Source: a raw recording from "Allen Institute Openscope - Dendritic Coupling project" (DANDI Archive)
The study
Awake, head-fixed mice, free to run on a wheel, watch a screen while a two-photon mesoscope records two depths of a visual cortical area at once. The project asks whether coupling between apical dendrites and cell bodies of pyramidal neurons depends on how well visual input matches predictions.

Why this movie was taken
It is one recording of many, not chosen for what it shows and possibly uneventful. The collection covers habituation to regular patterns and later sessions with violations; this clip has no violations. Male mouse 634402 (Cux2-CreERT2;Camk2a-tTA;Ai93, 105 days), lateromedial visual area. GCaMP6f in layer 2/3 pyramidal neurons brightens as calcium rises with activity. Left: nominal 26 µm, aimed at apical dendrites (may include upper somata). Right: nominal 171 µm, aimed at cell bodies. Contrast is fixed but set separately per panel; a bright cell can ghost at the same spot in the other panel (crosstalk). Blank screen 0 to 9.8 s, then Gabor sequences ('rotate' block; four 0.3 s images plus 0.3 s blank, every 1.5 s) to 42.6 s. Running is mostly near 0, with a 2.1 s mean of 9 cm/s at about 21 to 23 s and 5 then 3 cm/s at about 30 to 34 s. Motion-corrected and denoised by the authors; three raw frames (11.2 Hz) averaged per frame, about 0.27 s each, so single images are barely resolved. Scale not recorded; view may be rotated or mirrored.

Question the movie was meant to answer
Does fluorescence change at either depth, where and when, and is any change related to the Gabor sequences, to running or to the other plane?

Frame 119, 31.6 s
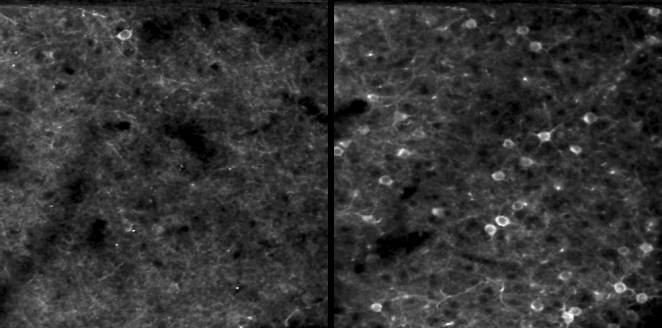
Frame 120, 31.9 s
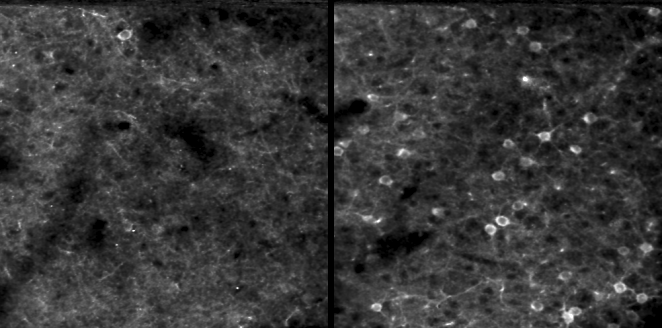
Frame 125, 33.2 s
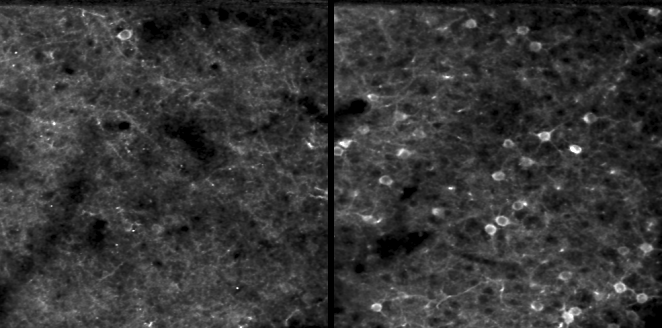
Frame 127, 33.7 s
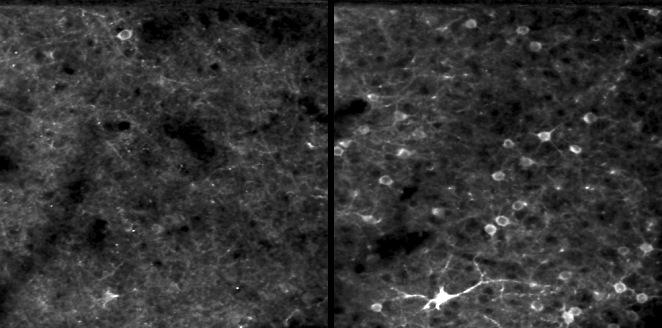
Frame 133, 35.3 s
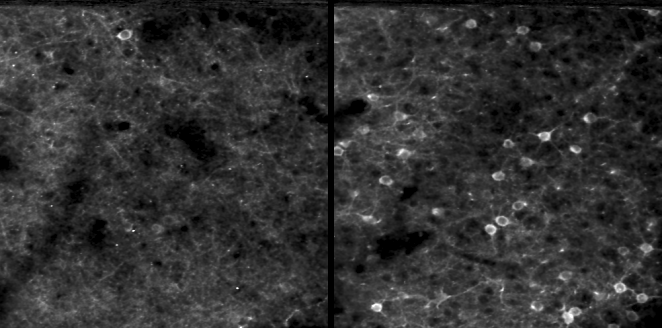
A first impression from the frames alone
A dendrite is visible about 2 s before its probable soma bursts. Seen: a long thin deep dendrite emerges by 31.1 s and stays visible at 31.6, 31.9, 32.7 and 33.2 s, while the soma it probably joins does not stand out. Soma and thick branches then become very bright at 33.5-33.7 s, and the cell fades to a faint outline by 35.3 s. Known: synaptic or local dendritic events can raise calcium without somatic spikes. Inference: dendritic depolarisation or NMDA-dependent calcium may have built up before the burst, during running and the shared neuropil rise. Alternatives are sparse spikes hidden by a dim soma, another cell's dendrite, or a small axial shift.

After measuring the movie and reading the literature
Early dendrite glow is probably a denoising echo
A thin branch that seems to light up two seconds before its neuron fires is most likely a faint copy of the later burst, spread about 30 camera frames backwards and forwards in time by the denoising applied before release.

The test that would settle this, repeating the measurement on the raw undenoised movie, could not be run. The cause below is therefore inferred from timing.

A layer 2/3 neuron in the deep plane fires a strong burst at 33.5-34 s. Its dendrite looks brighter from about 31 s while its soma does not, and the first reader proposed a dendritic build-up. The brightening is real in the pixels and belongs to this cell, since the dendrite lights continuously from the soma in the burst. Over the burst's own dendritic pixels it rises from about zero to 70-90 raw units over frames 117-123, with flat shifted-mask controls. The soma shows no change above its noise.

The missing half is what follows. The dendrite stays at nearly the same plateau after the burst, then drops at frames 137-139. Rise and fall each lie about ten movie frames, thirty raw frames, from the burst.

That suggested a processing window, so I tested other bursts. Pooling patches that start together, 230 of 254 onset groups in five movies from two mice have a leading plateau; at the patch level it is 796 of 951, against 410 of 922 at random times. The leading edge falls ten movie frames before the burst in five of five usable movies, at both 11.2 and 9.5 Hz. The bootstrap is tight in three and loose in two. A precursor set by biology should keep its seconds (2.7 against 3.2 s here), not its number of frames. A trailing edge at eleven frames appears in four of five. The third mouse's movie had no usable events.

Some results fit less well. Twenty-four groups show no plateau. The target's plateau, 11.6% of peak, is on the high side, reached by 21 of 162 patches in its movie. The soma is not always spared: in two other deep cells it carries 2-3% of peak, against 8-10% in their dendrites, while the target soma carries none. Three cells are too few to generalise that asymmetry. Fixed structures gained a few per cent contrast during running, which may add a little.

The most likely explanation is that a denoising network, predicting each frame from about thirty frames either way, leaks a weak image of the burst into earlier and later frames. The record confirms denoising but not the method. The nearest paper opened says such networks use past and future frames and become biased for fast dynamics; I found no report of this particular step, but the likely method paper was not open.

The observation stands; the dendritic interpretation is not supported. A real precursor of similar size cannot be excluded without raw data. In the five movies tested, faint signals within thirty raw frames of a burst should not be used to order dendrite and soma.

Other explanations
(1) True dendritic/NMDA calcium before the burst, about 4%. For: dendrite rises while the soma is flat; plateau on the high side. Against: same frame lag around unrelated bursts in 5 of 5 usable movies and two frame rates; similar plateau after the burst; other dendrites inspected gave 7.9-15.8% of peak.
(2) Axial shift with running, about 2% as main cause, possibly a small addition. For: fixed-structure contrast rises a few per cent at frames 120-126. Against: shifted masks flat, contrast does not fall when the plateau ends, and plateaus occur in 3 movies with recorded speed 0 throughout.
(3) Sparse spikes hidden by a dim soma, under 1%. Against: at frame 106 the soma mask rose about 300 units and the dendrite about 40, the reverse pattern.
(4) Another cell's dendrite, under 1%. Against: continuous with the soma in the burst.

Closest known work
Nearest opened: PMC10555843 (SUPPORT; passages). Says DeepInterpolation and DeepCAD-RT predict the current frame from past and future frames and become highly biased when dynamics are fast relative to imaging. Same: the kind of artefact. Differs: voltage imaging; no step at a fixed window edge and no mock dendritic precursor in the passages read. Left as new: only the size and frame lag of the leak in these files.
PMC8833814 (DeepInterpolation; tried, not open): probable method, unverified, and may itself describe the window or leak.
PMC9440141 (passages): temporal windows of about 70-300 frames for DeepInterpolation/DeepCAD; no leak report seen.
PMC11519979 (DeepVID v2; passages): compares such networks; no leak report seen.
PMC6974354 (passages): in slices, L5 dendrites can show calcium events undetected in the soma at low spike output. Same: dendrite without soma; differs: evoked events, not a 2-3 s precursor.

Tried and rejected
Lateral motion; axial shift as main cause; another cell's dendrite; hidden spikes.
Measurements that did not fit or could not be used: soma leak is not uniformly nil (deep cell c51 soma +45 units against SD 4.4, 3% of peak, whereas the target soma shows none); deep cell c79's dendrite plateau is only 58 against SD 27.8, with earlier activity overlapping; the superficial cell's soma fell by 256 and the x255 soma was erratic, so neither soma could be compared. In rec_15985541 the largest trailing fall was at the search limit (+6), so its trailing edge is unresolved, and in rec_15984056 the trailing-edge bootstrap spans 6-12. rec_15984748: 0 usable events in two searches.
Could our processing cause it? Averaging three raw frames blurs by one movie frame at most, not ten. The fixed contrast and gamma act frame by frame. Ring, high-pass and median subtraction are the same at random times, where no step appears. Video compression was not tested separately, but a codec step should follow the file's frame number, not each burst. The authors' denoising of the source file is the processing step that could produce it.

